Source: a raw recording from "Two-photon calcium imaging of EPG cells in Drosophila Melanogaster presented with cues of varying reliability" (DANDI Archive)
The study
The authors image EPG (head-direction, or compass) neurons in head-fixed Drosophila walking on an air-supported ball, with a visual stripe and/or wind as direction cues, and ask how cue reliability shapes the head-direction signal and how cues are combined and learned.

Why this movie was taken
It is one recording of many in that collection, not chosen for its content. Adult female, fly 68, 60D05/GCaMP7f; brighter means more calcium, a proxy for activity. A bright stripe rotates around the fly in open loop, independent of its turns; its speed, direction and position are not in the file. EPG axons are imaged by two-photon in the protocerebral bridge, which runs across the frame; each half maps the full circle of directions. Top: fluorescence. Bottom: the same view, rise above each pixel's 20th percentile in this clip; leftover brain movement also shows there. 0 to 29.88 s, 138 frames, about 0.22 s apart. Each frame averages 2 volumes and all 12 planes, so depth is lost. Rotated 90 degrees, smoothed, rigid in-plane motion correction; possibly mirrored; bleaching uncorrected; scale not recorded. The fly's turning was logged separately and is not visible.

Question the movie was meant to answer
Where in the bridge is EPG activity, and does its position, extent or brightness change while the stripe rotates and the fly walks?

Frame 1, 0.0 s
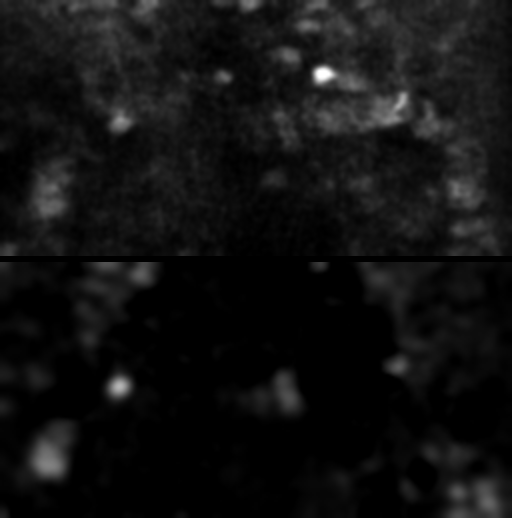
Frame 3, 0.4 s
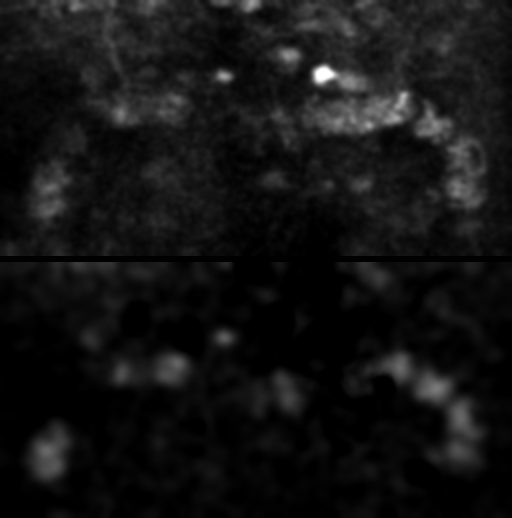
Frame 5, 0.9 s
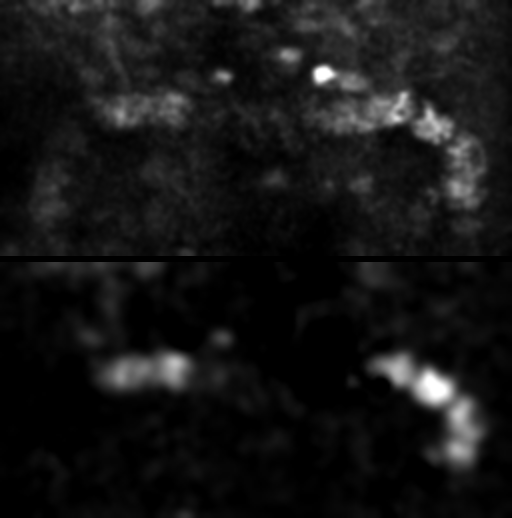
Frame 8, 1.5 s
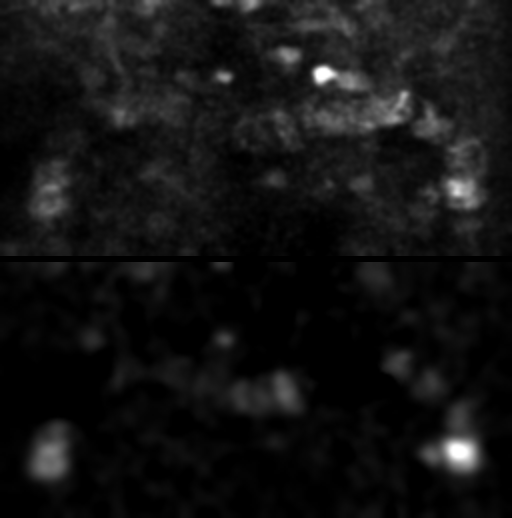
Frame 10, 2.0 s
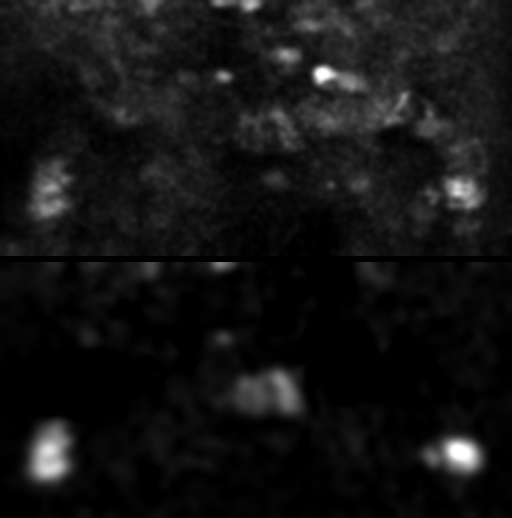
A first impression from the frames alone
Both end points of the swing shift the same way early on, then partly return late. Early on, the outer extreme reaches the second outer arm (0.9, 5.0 s) and the inner extreme includes a bright second outer tip (2.0 s), still moderate at 5.9 s. By 6.8-7.6 s the outer extreme centres on the bend and inner arm, and the inner extreme on the midline and first outer end with the tip nearly silent. The second outer arm rejoins strongly at 22.0, 23.8-24.6 and 29.9 s. The two extremes moving together suggests that the whole swing is rotated on the ring, beyond a change of route. Inference: a slow offset from the fly's own turning, or a change in the visual map, may be added to the fast cue-driven swing. The earlier notes described a change after 6 s but not a common shift of both ends.

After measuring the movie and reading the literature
Compass swing ends move oppositely, not together
As a bright stripe circles a fly, its compass activity swings between two directions, and in the first seconds the two ends of the swing lie elsewhere, but they differ in opposite directions, which does not fit the idea that the whole swing was rotated.

Each half of the bridge maps the full compass circle, so its outer end and its midline end are neighbours on the ring. Judging shifts by eye along the bridge is therefore risky.

The decisive missing test is stripe position at each cycle; it is not in the file, so cause stays open. The test that could be run, ring phase at both turning points, came out against the common shift.

The reader's glomeruli do change: the outer tip and second outer arm are brighter early, and the second outer arm returns at 22-24 s. But the two ends have opposite signs in 10 or 11 of 14 usable cycles, depending on how turning points are chosen (rho -0.76 or -0.66). An imposed common shift is detected as positive, +0.83. The large early displacement rests on 2 far and 2 of 3 near turning points, and without them the anticorrelation is uncertain. The late return belongs to the far end only. After 6 s the fly turns almost 200 deg while the midpoint hardly moves.

Two other movies give the same opposite movement: the same fly with a slower stripe (5 of 5 cycles) and fly 63 (12 or 14 of 15, but not significant while walking alone). Fly 63 is also a warning: its bump mostly circulates, so opposite end movement does not need a change of route and may partly come from the geometry of a slow offset on an unevenly sampled ring.

In the main movie the bump passes through the outer R8 side in 4 of 31 half-cycles, all before 6 s, and through the R4 side in 27. The slow component shrinks and reappears on the opposite side, and does so again in the same fly's other movie. This supports a change of side. Against a clean version: the two routes alternate between 3 and 6 s, the slow component turns by about 80 deg while large in the first 3 s, and net phase is -522 deg, so some cycles go round. A brief rotation in the first 3 s is not excluded.

Averaging matters. Two volumes a frame give about 9 frames per cycle, and the end windows average about 3; calcium decay blurs them; 12 planes are merged. Cross-fading between two places could look like a swing, and exact angles are uncertain. Off-bridge spots also settle early. None of this readily makes R8 switch on, off and on in both halves.

The source paper's passages read do not discuss this; Extended Data Fig. 7 may plot it.

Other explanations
1. Whole swing rotated by the fly's turning (reader). For: about -91 deg of turning in the first 4 s; the slow part turns by about 80 deg between 1 and 2.9 s. Against: opposite end movement; midpoint slope -0.06 deg per deg of heading after 6 s, although rho is -0.57, p=0.07 (-0.20 under another normalisation). As the account of the whole movie 0.07; a brief rotation within 0-3 s cannot be excluded (0.2).
2. Rotated visual map. Not testable without stripe position. Against: axis stable after 6 s. Likelihood 0.05.
3. Measurement geometry: uneven glomerulus weights or a slow baseline offset make ends move oppositely in any movie. For: it appears in all 3 movies analysed, including a circulating bump, with similar axes of 36, 41, 37 deg. Against: grid jitter keeps the sign, fly 62 has a different axis, mostly 124-161 deg, an imposed rotation is detected, and single glomeruli show the change in raw units. Contribution 0.35.
4. Settling or depth drift in 0-6 s. For: a check. Against: rapid on-off of R8 in both halves. Sole cause 0.05; effect on exact angles 0.3.
5. Start-up transient. For: 0-4 s is irregular. Against: in the same fly's other movie the side changes near 11 s. Likelihood 0.3.

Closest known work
PMC12321575 (opened, passages): nearest; same data and stimulus, and a model in which cue input competes with angular velocity; end points not described in what was read. What is left as new is only the opposite movement of the ends, in 3 of 3 movies from 2 flies, which may be geometric. PMC5440168 (opened, searched for open-loop text, no match): velocity integration in the compass. PMC12724720 (opened, passages): flashed bars paired with stimulation; different question. PMC5328262, PMC11349202, PMC5306390: search openings only, models. PMC8115876 and PMC7753972 could not be opened.

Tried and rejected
Common rotation of both ends over the movie. Midpoint following heading after 6 s. Half-speed stripe with two-cycle alternation (half-frequency power 0.2% of peak). Drift as sole cause. Unwrapped phase, because the halves unwrap differently when vector strength is low. My own first version, a clean side change with pure sign reversal and pure to-and-fro swing, was narrowed after a check and rereading a check. Could not be run: stripe position at each cycle, and glomeruli separated in depth. The last search was refused.

